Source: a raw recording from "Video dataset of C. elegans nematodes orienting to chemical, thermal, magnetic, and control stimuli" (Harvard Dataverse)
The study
The authors film groups of wild-type adult C. elegans on agar in chemical, thermal or magnetic gradients or fields and in control conditions, to compare the worms' behavioural strategies. Centroid tracks were made from such movies; this is the version without track overlay.

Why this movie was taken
It is one of many repeat assays, not chosen for what it shows. Nominally 20-30 N2 day-1 adults were placed together in a droplet at the centre of a 10 cm agar square; they can crawl away only once it is absorbed, at an unrecorded time. Coils apply a 0.65 gauss field; its onset and direction in the image are unknown. Single greyscale view, no fluorescent marker; worms are small bright curves that merge when clumped and may leave or re-enter the view. Only the central ~36 mm is seen, about 56 µm/pixel (inferred). 360 frames, 5 s apart, about 30 min (inferred; no printed clock). Body undulations are not resolved. Background subtraction and dimming of static features also dim worms that stay put and leave dark halos around clumps; fixed marks are taken as plate features, reflections or pen marks of unknown meaning.

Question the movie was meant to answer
How do the worms move and distribute over time from the central release point in an Earth-strength magnetic field?

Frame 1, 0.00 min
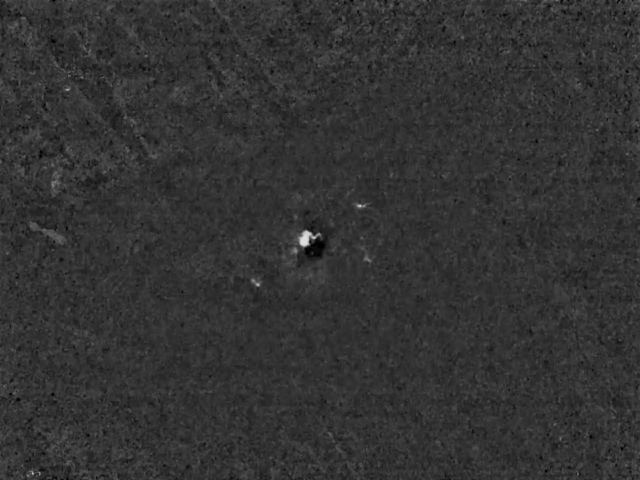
The system is a group of freely behaving adult C. elegans, each about 1 mm long, on bare agar. A worm crawls by passing alternating dorsal and ventral muscle contractions along its body while a thin water film presses it to the surface. Its sensory neurons change how often forward runs are broken by reversals and sharp turns, and they can also bias steering within a run. In other work, worms oriented to Earth-strength fields through the AFD sensory neurons and the TAX-4 channel, although later studies dispute this. The assay asks whether a 0.65 gauss field shapes how the worms spread from their release point. Outward dispersal alone would not show this, because worms off food disperse anyway.

Most of the group is still at the release point, packed into a bright mass about a worm length across, too merged to count. Capillary forces in the remaining droplet probably hold them there, since thrashing in liquid gives little net travel. One sinuous worm extends from the mass, either leaving or only partly free. The dark patch beside the clump is probably a subtraction halo, so it says nothing about the droplet's edge. A few faint marks within several millimetres may be early escapers, but only movement can confirm that. No directional preference can be judged yet.

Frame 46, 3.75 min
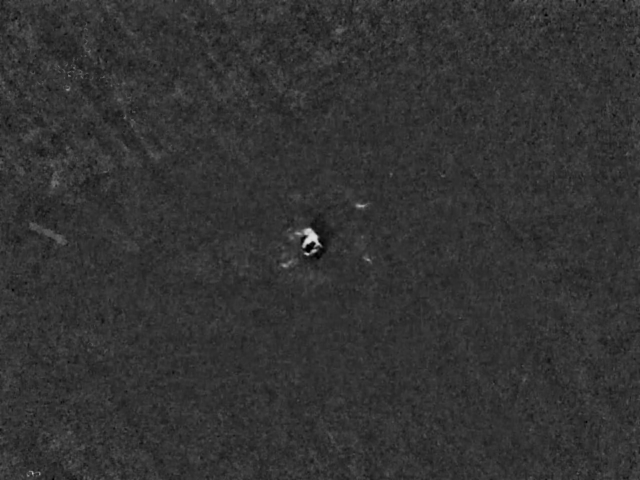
The worms are active but still confined to the release point, so dispersal has barely begun. The clump repeatedly changed shape without travelling, and its compact mass has opened into strands around a darker gap, as bodies bend and slide past one another. Crawling adults typically cover about 0.1-0.2 mm per second, enough to leave this view within minutes, so inactivity is an unlikely explanation. More probably, remaining liquid still holds them: surface tension draws bodies together, and swimming strokes gain little traction.

One suspected escaper was a worm, and it came back. It lay nearly 4 mm out until about 0.4 min, then crawled straight to the clump at roughly 0.16 mm per second and merged with it by about 0.7 min. A worm can therefore crawl normally on the agar outside and still rejoin the group, by chance, by local search or by meeting the liquid's edge.

From about 0.8 min, faint signals come and go roughly 1-2 mm from the clump, mostly on one side. These may be worms working at the droplet's edge, or glints from its shrinking rim. The two other suspected escapers have not moved, so they may be resting worms or plate marks.

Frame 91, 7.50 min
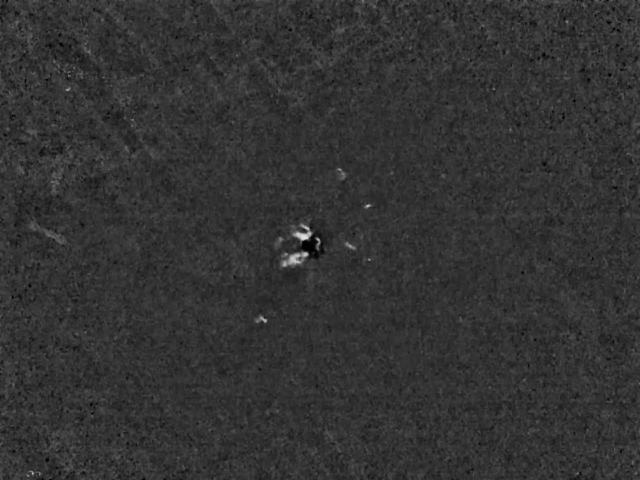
The first excursions have begun, but only a few worms are crawling freely while most remain at the release point. The clump has loosened into separate groups and one sinuous adult, within about 2-3 mm. Strands repeatedly parted and rejoined, so this is not yet steady spreading; thinning liquid may be giving bodies intermittent traction. Earlier faint signals beside the clump now join resolvable strands, favouring worms over glints.

One worm came clear of the group at about 6 min and is now about 5 mm out. It curved outward at roughly 0.08 mm per second until about 7.1 min, slightly below typical crawling speed, then stopped making ground and has stayed within about half a millimetre. A run ended by a pause or repeated turning fits this better than weak propulsion throughout.

At least two of the still signals beyond the other side were resting worms. One curved away from its place after about 6 min and shifted toward the clump; the other crawled about 2 mm outward. Each left a small fixed mark where it had lain. What ended their rest is unknown. These few worms share no common heading, so the field's influence cannot yet be judged.

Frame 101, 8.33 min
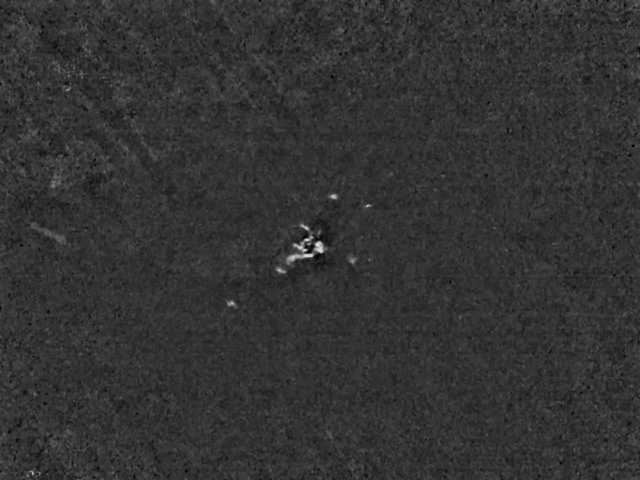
The group is still loosening more than spreading: most worms keep rearranging within about 2 mm of release, while those outside alternate between local turning and short runs. The upper mass has resolved into narrow strands, and bodies now lie across the gap beside it. The lower group has stretched outward, and a probable single worm lies just beyond its tip, though it parted only at the end and could rejoin. Patchily thinning liquid would explain why some bodies gain traction before others.

The worm about 5 mm out first stayed nearly in place while changing orientation, then from about 8.08 min ran at 0.08-0.1 mm per second, near typical crawling speed. This supports pauses and turns, rather than weak propulsion, as the cause of its earlier low net speed. A second worm crawled about 1.3 mm back toward the group. Opposite radial headings suit local search off food, but so few worms cannot test a field effect.

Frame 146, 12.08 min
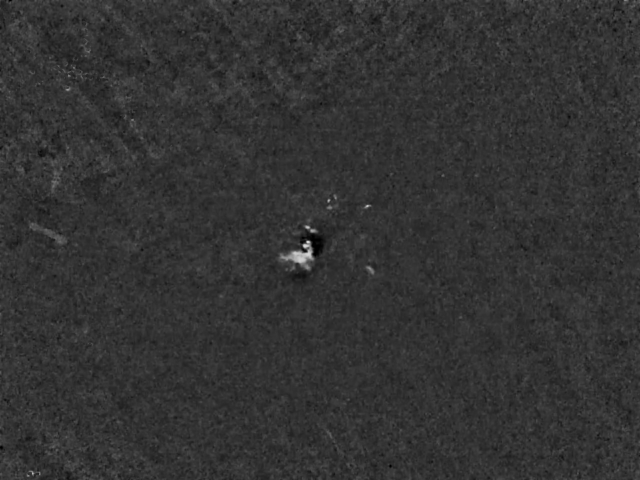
The group's dispersal has stalled and reversed, and most worms are again packed at the release point. The worm that parted from the lower tip was no longer separate by 9 min. The farthest worm reached about 6 mm out at 8.67 min, turned slowly there, then from about 9.6 min crawled inward at up to 0.1 mm per second. It came within 3 mm, swerved back out to about 4 mm at 10.4 min, then turned in again and merged with the group by about 10.9 min. That detour suits turning and searching better than a steady homing course.

A second worm also came back: one that had lingered about 2.5 mm out beyond the opposite side stretched toward the group and probably merged with it by about 11.4 min, leaving fixed specks. A third crawled about 1 mm outward by 9.6 min, then lingered. The clump kept opening into strands, but has now gathered into a merged mass on one side.

Residual liquid recapturing bodies at its edge could explain the returns, as could the frequent turns of local search. Social clustering is less likely, since N2 aggregates weakly. A sustained field-guided heading is not evident.

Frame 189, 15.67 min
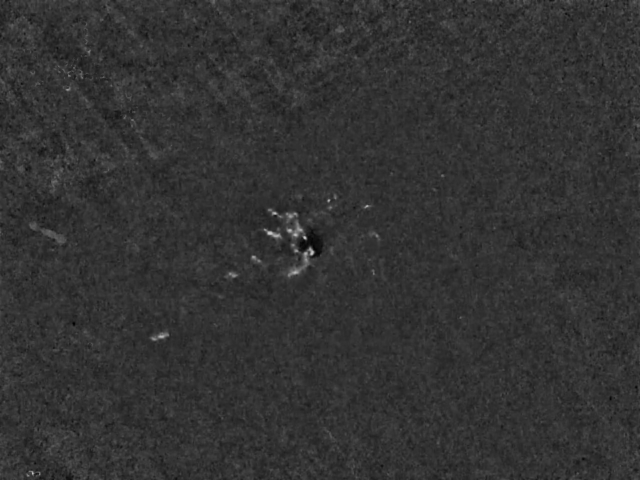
The group is now breaking up for real: most worms that had repacked at the release point have loosened into separate strands and individuals. Loosening still came and went until about 14.5 min, including one worm that went out roughly 2.5 mm and came back, then spread sharply. By the end they form a broken arc 2-3 mm wide around the vacated centre, with two more adults about 3 and 5 mm out. This probably means the liquid has thinned enough for bodies to break surface tension and gain traction, though some worms remain merged.

One adult left at about 14 min and ran outward at roughly 0.14 mm per second, turning by roughly 60° on the way. From about 14.9 to 15.4 min it turned and backtracked near 8-9 mm, then ran on and is now about 10 mm out. Across the release point, the lingering worm left its place after 15.1 min and crawled about 2 mm sideways around the group, leaving small marks behind.

The new leavers share one side. A field response could do this, but so could the packed mass having already lain on that side, a lopsided drop or a few correlated exits, and the leader's turns argue against a fixed heading.

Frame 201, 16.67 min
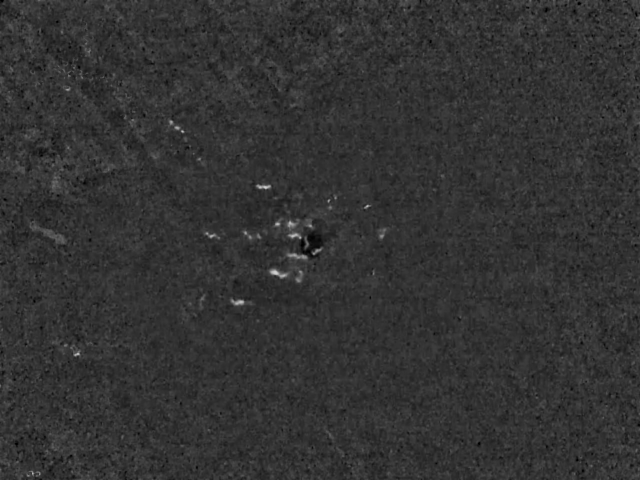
The group has passed from loosening into dispersal: as the liquid's hold probably weakens, several adults are free to make sustained forward runs. The packed strands have resolved into mostly separate bodies, at least two of them still in the vacated centre.

One leaver crawled from about 5 to 10 mm out between 16.00 and 16.67 min, at roughly 0.14 mm per second. The leader was equally fast, reaching about 15 mm by 16.34 min, then stopped and came back about 1 mm, by a reversal or a turn. Another paused near 7 mm out and faded, as subtraction dims a resting worm. Runs broken by pauses and reorientations fit off-food search.

Across the release point, the worm that crawled around the group has settled nearly 4 mm out and shifted only about half a millimetre. It changes posture without running, so that side holds an active worm but no departure.

The leavers fan over roughly 70° on one side. That bias is now clearer, but a shared exit from the drop still explains it as well as the field.

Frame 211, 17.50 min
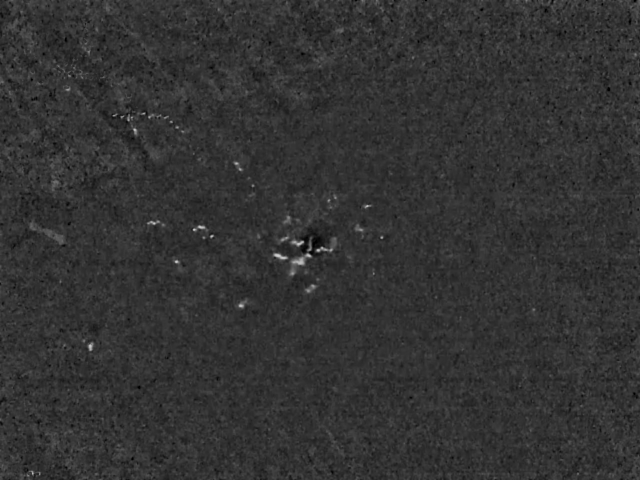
The adults are alternating outward runs with reorientations, and one records its gait in the agar. The leaver heading 10 mm out on one flank ran about 3 mm along a curve at roughly 0.13 mm per second. It left fixed, evenly spaced marks about 0.45 mm apart, probably grooves made once per body wave. From about 17.25 min it backed roughly 1 mm along this track, then left it at a steep angle, fitting a reversal and sharp turn.

Another worm turned near 6 mm and ran outward again; the leader stayed about 14 mm out, changing orientation. The worm that faded near 7 mm probably resumed crawling, supporting a rest. Several bodies still mingle around the release point, and one moved out about 2.5 mm on a new side.

Across from the leavers, the worm nearly 4 mm out crawled about 1.3 mm back toward the group. It left a fixed speck where it had lain, which supports reading the similar specks around it as track marks.

Curved runs and turns argue against one fixed heading, but the one-sided spread remains unexplained.

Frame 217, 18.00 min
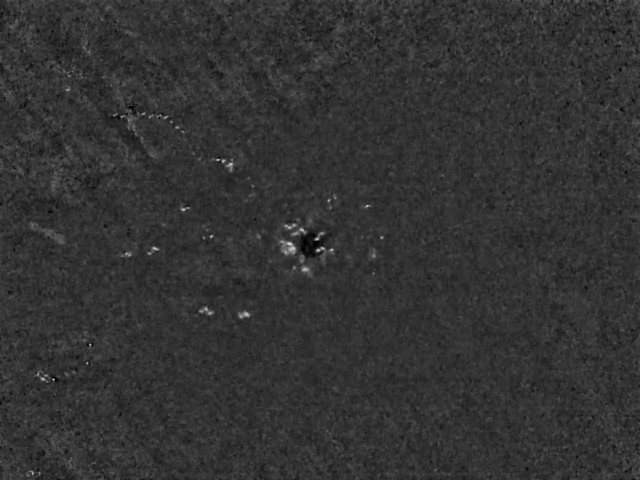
The free adults keep searching through runs and reorientations, and the spread widens mostly on the side already favoured. The leader ended its stay near 14 mm, curved into a new run at about 0.1 mm per second and is now about 17 mm out. It too left a beaded track, supporting the idea that body waves groove the agar. A worm on the middle heading ran nearly 3 mm to about 10 mm out, while its neighbour briefly doubled back, then looped outward again. Nearer the group, another advanced about 1 mm and partly retraced it.

Updating my earlier note, the worm leaving on a "new side" curved toward the others' side, covering about 4 mm at roughly 0.13 mm per second. It trails another worm, perhaps by chance. This strengthens the bias, though not its magnetic explanation.

At release, several strands remerged into a rounded patch about 1 mm wide, so some worms probably remain held by residual liquid or contact.

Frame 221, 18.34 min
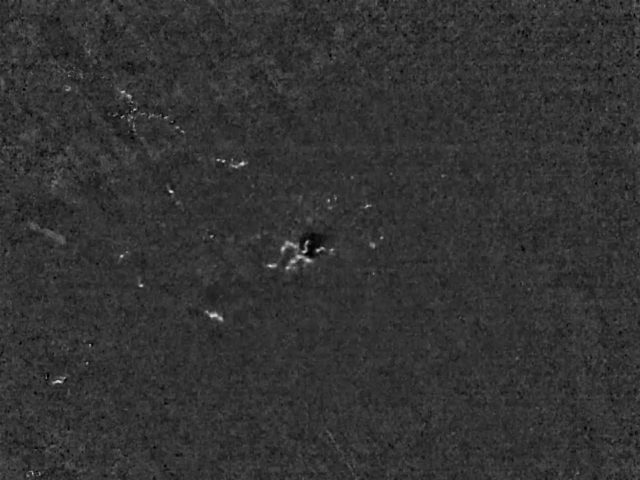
The release-point cluster is loosening again while most free worms reorient, so the group's net spread barely changes over these 20 seconds. The rounded patch has opened into a chain of touching strands, with an S-shaped crawler in the vacated centre and one worm emerging about 2.5 mm out. The remerging I noted was therefore brief, and the hold on those bodies, whether liquid or contact, is weak. The strands have shifted toward the side already favoured.

The leader backed or turned, losing about 1 mm. Another flank worm came inward by nearly as much, while the one with the beaded track ran about 1.5 mm outward. On the middle heading, one worm probably turned almost at right angles and crawled about 2 mm; its neighbour lingered.

The two trailing worms met as the follower advanced and the front one backed slightly, and their bodies have stayed merged since about 18.17 min. Touch may have slowed them, or they simply met by chance. Such scattered headings favour local search over one field-set course.

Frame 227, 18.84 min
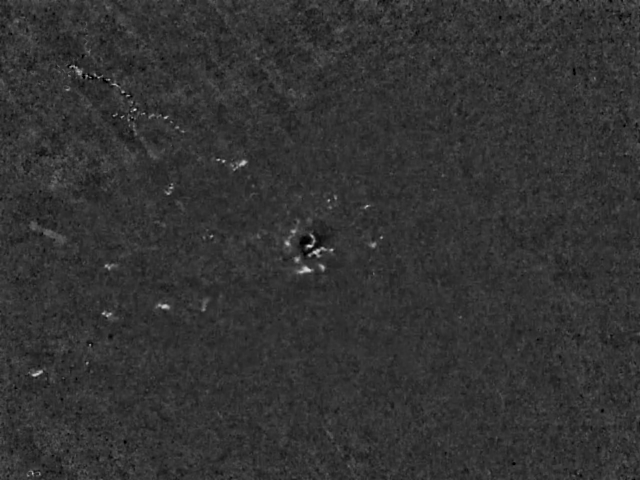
The group is dispersing mainly through worms already free, while those at the release point still lose ground after attempts to leave. The worm I described as emerging 2.5 mm out was drawn back or crawled back by about 18.67 min, so that was not a departure. The strands now form a broken ring about 2.5 mm wide, with one adult bent into a C inside. Residual liquid at the ring could hold them, but frequent turning would look similar.

Outside, the leader first backed about 1.7 mm, then ran outward at roughly 0.13 mm per second to nearly 17 mm. The beaded-track worm ran about 3 mm in 20 seconds, leaving fresh grooves, then nearly stopped around 16.5 mm.

The merged pair drifted outward together and parted near 18.75 min. The front worm continued, while the other lagged and turned, so their contact was transient.

No new sector was entered: the bias persists, its cause unresolved.

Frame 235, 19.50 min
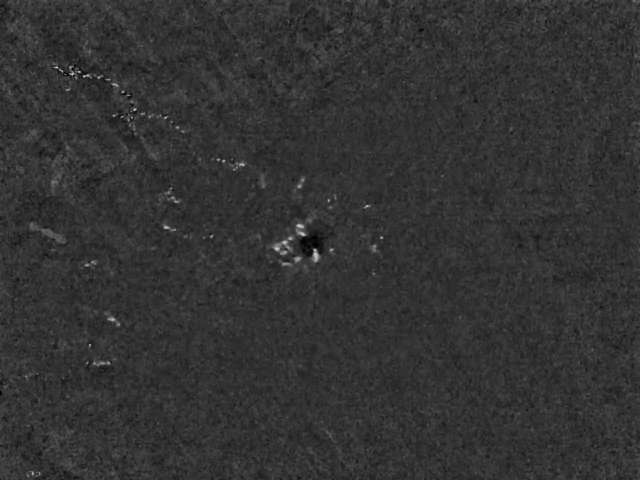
The group is shifting further toward the favoured side, and free adults are redirecting there rather than holding one outward line. The trailing worm that lagged after contact turned sharply off its partner's route. It then arced across into the middle sector, covering about 5 mm at roughly 0.13 mm per second, typical sustained crawling. Its partner probably kept going outward, about 5 mm, passing near another worm that had run outward about 1.4 mm and then come back. The leader reached the edge of view and now shows only faint marks, so it probably left.

At the release point, the ring has collapsed into a network of strands on the favoured side, leaving one bright body, perhaps two worms, in the vacated centre; liquid may be holding fewer bodies. One adult emerged on the flank to about 3.5 mm, slightly widening the fan, while a beaded-track neighbour crawled about 1.4 mm inward.

The group's lean is now clearer, but crossings and reversals still argue against a shared field-set course.

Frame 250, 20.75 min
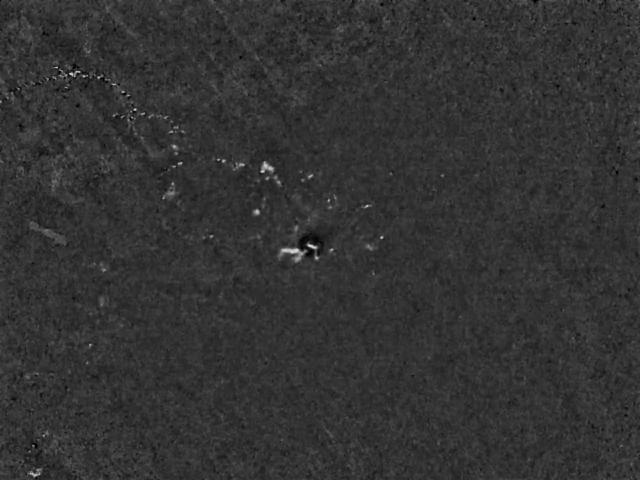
The release point is emptying: the strand network has given way to roughly three or four bodies, one lying at full length and another bent inside the vacated centre. It first opened, then briefly re-formed a ring until about 20.2 min. A string of worm signals then reached outward along the upper flank, and several worms, too merged to count, are now gathered about 5 mm out. Less residual liquid probably remains to recapture bodies. The gathering may reflect local turning or chance contact along a shared route.

Farther out, one middle-sector worm met or passed another, then crawled about 3.5 mm across toward the upper flank, leaving a beaded track. The first beaded-track worm, long stalled, ran about 3.5 mm to the edge of view after 19.92 min and probably left, while another reached the lower corner, about 20 mm out. Two others lingered and faded, probably resting or moving little.

The departures strengthen the group's lean, but a common exit route could still produce it. Specks opposite show no outward run.

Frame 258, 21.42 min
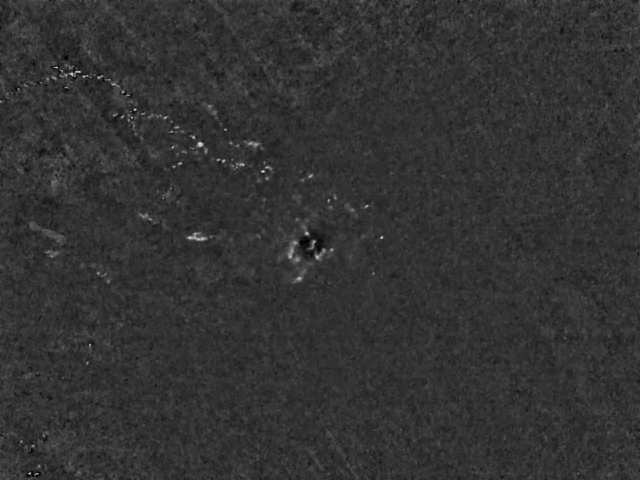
The gathering on the upper flank has broken up, and several resting adults have resumed crawling, so it was a temporary pause in dispersal. From about 21.0 min its worms drew apart, leaving small residual marks, probably grooves. One crawled farther out along the flank's outer edge, while another stayed within about 1.5 mm. Nearby, a worm came inward about 1.5 mm, then stayed compact and nearly still from about 21.1 min, perhaps coiled or resting.

Two adults left in single file toward the middle sector. The follower covered about 5 mm at roughly 0.14 mm per second, caught the slower leader and now overlaps it, by chance or by sharing a path. Beyond them, a lingering worm moved off about 2 mm, and another ran about 3 mm outward.

Across the release point, the long-lingering worm also resumed, crawling nearly 3 mm around the group rather than away from it.

At release, strands have opened around an S-shaped worm, with one adult about 2 mm out on the lower side. Correcting my earlier note, three or four bodies was probably an undercount. The lean persists, its cause unresolved.

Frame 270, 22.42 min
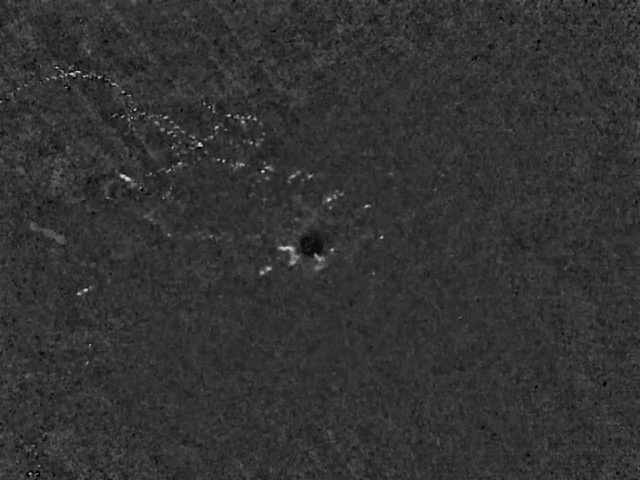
The free adults are still travelling, and the vacated centre has stayed almost clear since about 21.75 min. The S-shaped worm is gone from it, though it may have joined the strands on the favoured side. Those strands are now two small groups, with one worm just clear at about 3 mm; earlier re-formations mean this may not last.

On the upper flank, two worms turned back from their outward courses and laid beaded tracks that together outline a loop about 2.5 mm wide. One came inward over 2 mm, then turned sharply and ran outward again; the other curved round the far end, as local search would produce. The compact worm beside them was resting: by 21.5 min it moved off and crawled over 4 mm into the middle sector at roughly 0.12 mm per second, leaving a bright fixed mark. There the single-file pair parted, and at least one turned sharply toward the same place; bodies converged near 22.25 min, leaving one clear body.

One worm reached the edge of view at roughly 0.1 mm per second and probably left; a faint one near 13 mm resumed crawling. Across the release point, the worm that crawled around the group paused about 3 mm out, then turned inward.

Such looping weakens the case for a fixed heading, but the lean remains.

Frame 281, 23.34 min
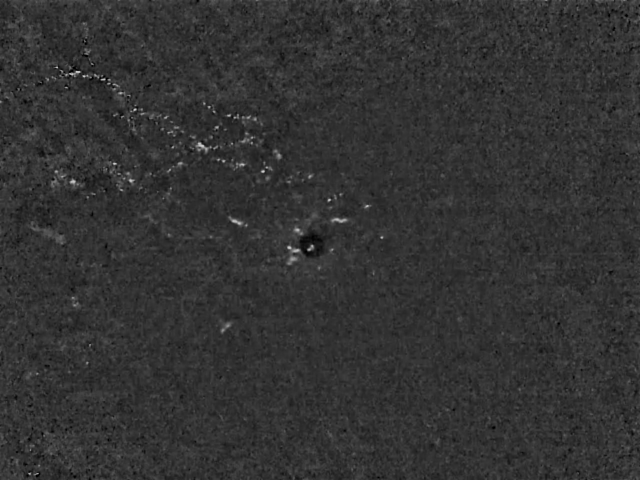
The group is exporting worms from the release point again, in diverging directions, while one long-absent worm returns. The worm that had stayed 3-4 mm out across from the fan crawled inward and probably merged with the group's upper rim by about 22.9 min. Soon afterwards a worm left that rim and lies extended about 2 mm out, facing away from the main fan; whether it is the same animal cannot be told.

The worm just clear at 3 mm curved away along the lower side to about 6.5 mm, reaching roughly 0.1 mm per second. A second adult pulled free of the strands and crawled at a similar speed to over 4 mm in the middle sector. The remaining strands on the favoured side have shortened, and one small body has re-entered the centre, so any liquid hold is probably weak.

Farther out, one upper-flank worm ran about 6 mm outward at roughly 0.12 mm per second, partly beside older tracks. The converged middle-sector bodies separated, confirming at least two worms; one moved outward about 2.5 mm. The resumed worm near 13 mm ran outward about 2 mm, stalled, then came back over 1 mm.

These differing exits slightly weaken the shared-direction reading, but the lean remains.

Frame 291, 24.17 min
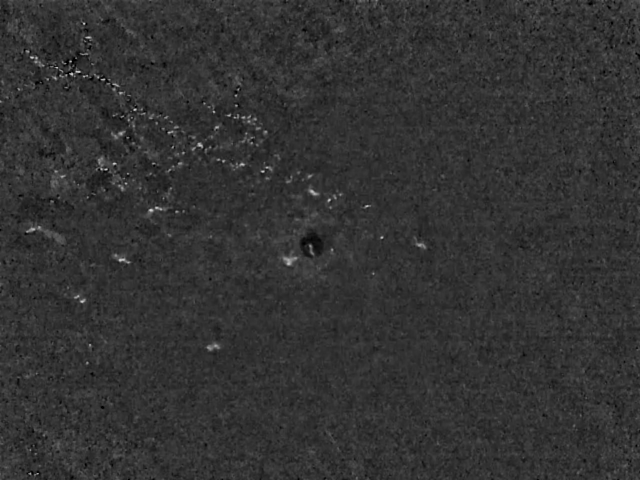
The group now sends out its first sustained run on the side away from the main fan. The adult I described as facing away curved about 5 mm over 50 seconds, about 0.1 mm per second, to reach 6 mm out. It shows that free worms are not excluded from that side, though one exit barely offsets the group's lean.

The middle-sector worm crawled steadily about 5 mm outward, leaving a beaded track. Another probably left the crowded middle sector inward, hooked around and then headed outward along the lower side at roughly 0.14 mm per second, a course suggesting reorientation rather than a held bearing. The lower-side worm mostly turned near 7 mm before edging outward to about 8 mm, while another ran about 2 mm toward the edge of view.

At release, the strands have dwindled to one merged group, probably two or more worms, beside a body that straightened and swung in the vacated centre without leaving. A second body slid out of the centre at about 23.5 min and probably skirted its rim, since an adult then emerged on that course and now lies about 3 mm out on the upper flank.

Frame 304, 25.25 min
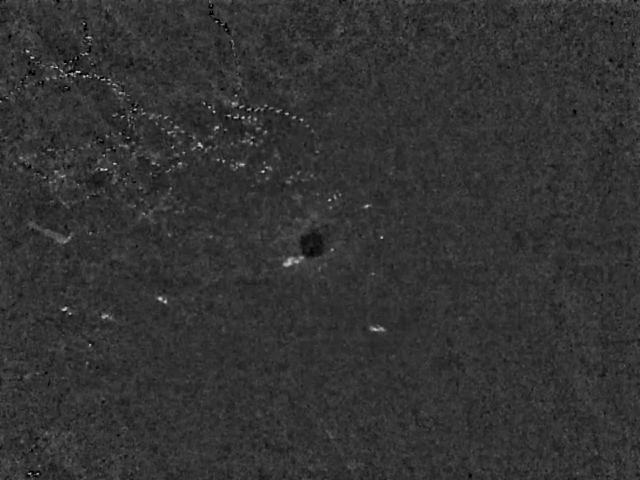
The free adults keep arcing and turning, so new ground is gained without a shared heading, while the release point holds only a short chain of touching bodies. The worm I saw in the vacated centre was gone by 24.34 min and probably joined that chain at the rim, which has since elongated.

The longest run came from the adult near 3 mm on the upper flank: it crawled about 9 mm at roughly 0.14 mm per second, bending through more than a right angle and leaving a beaded arc across the older tracks. Another probably left the view there after a run of about 4 mm.

The worm opposite the main fan did not hold its outward course. It curved at roughly 0.12 mm per second, peaked near 8 mm and is now 6 mm out, heading toward the fan's lower side. On that lower side, one worm first came inward about 2 mm, then turned and ran outward nearly 4 mm. A neighbour ran 2 mm, then stalled. Farther out, one more reached the edge.

These sweeping arcs fit local search; the lean remains unexplained.

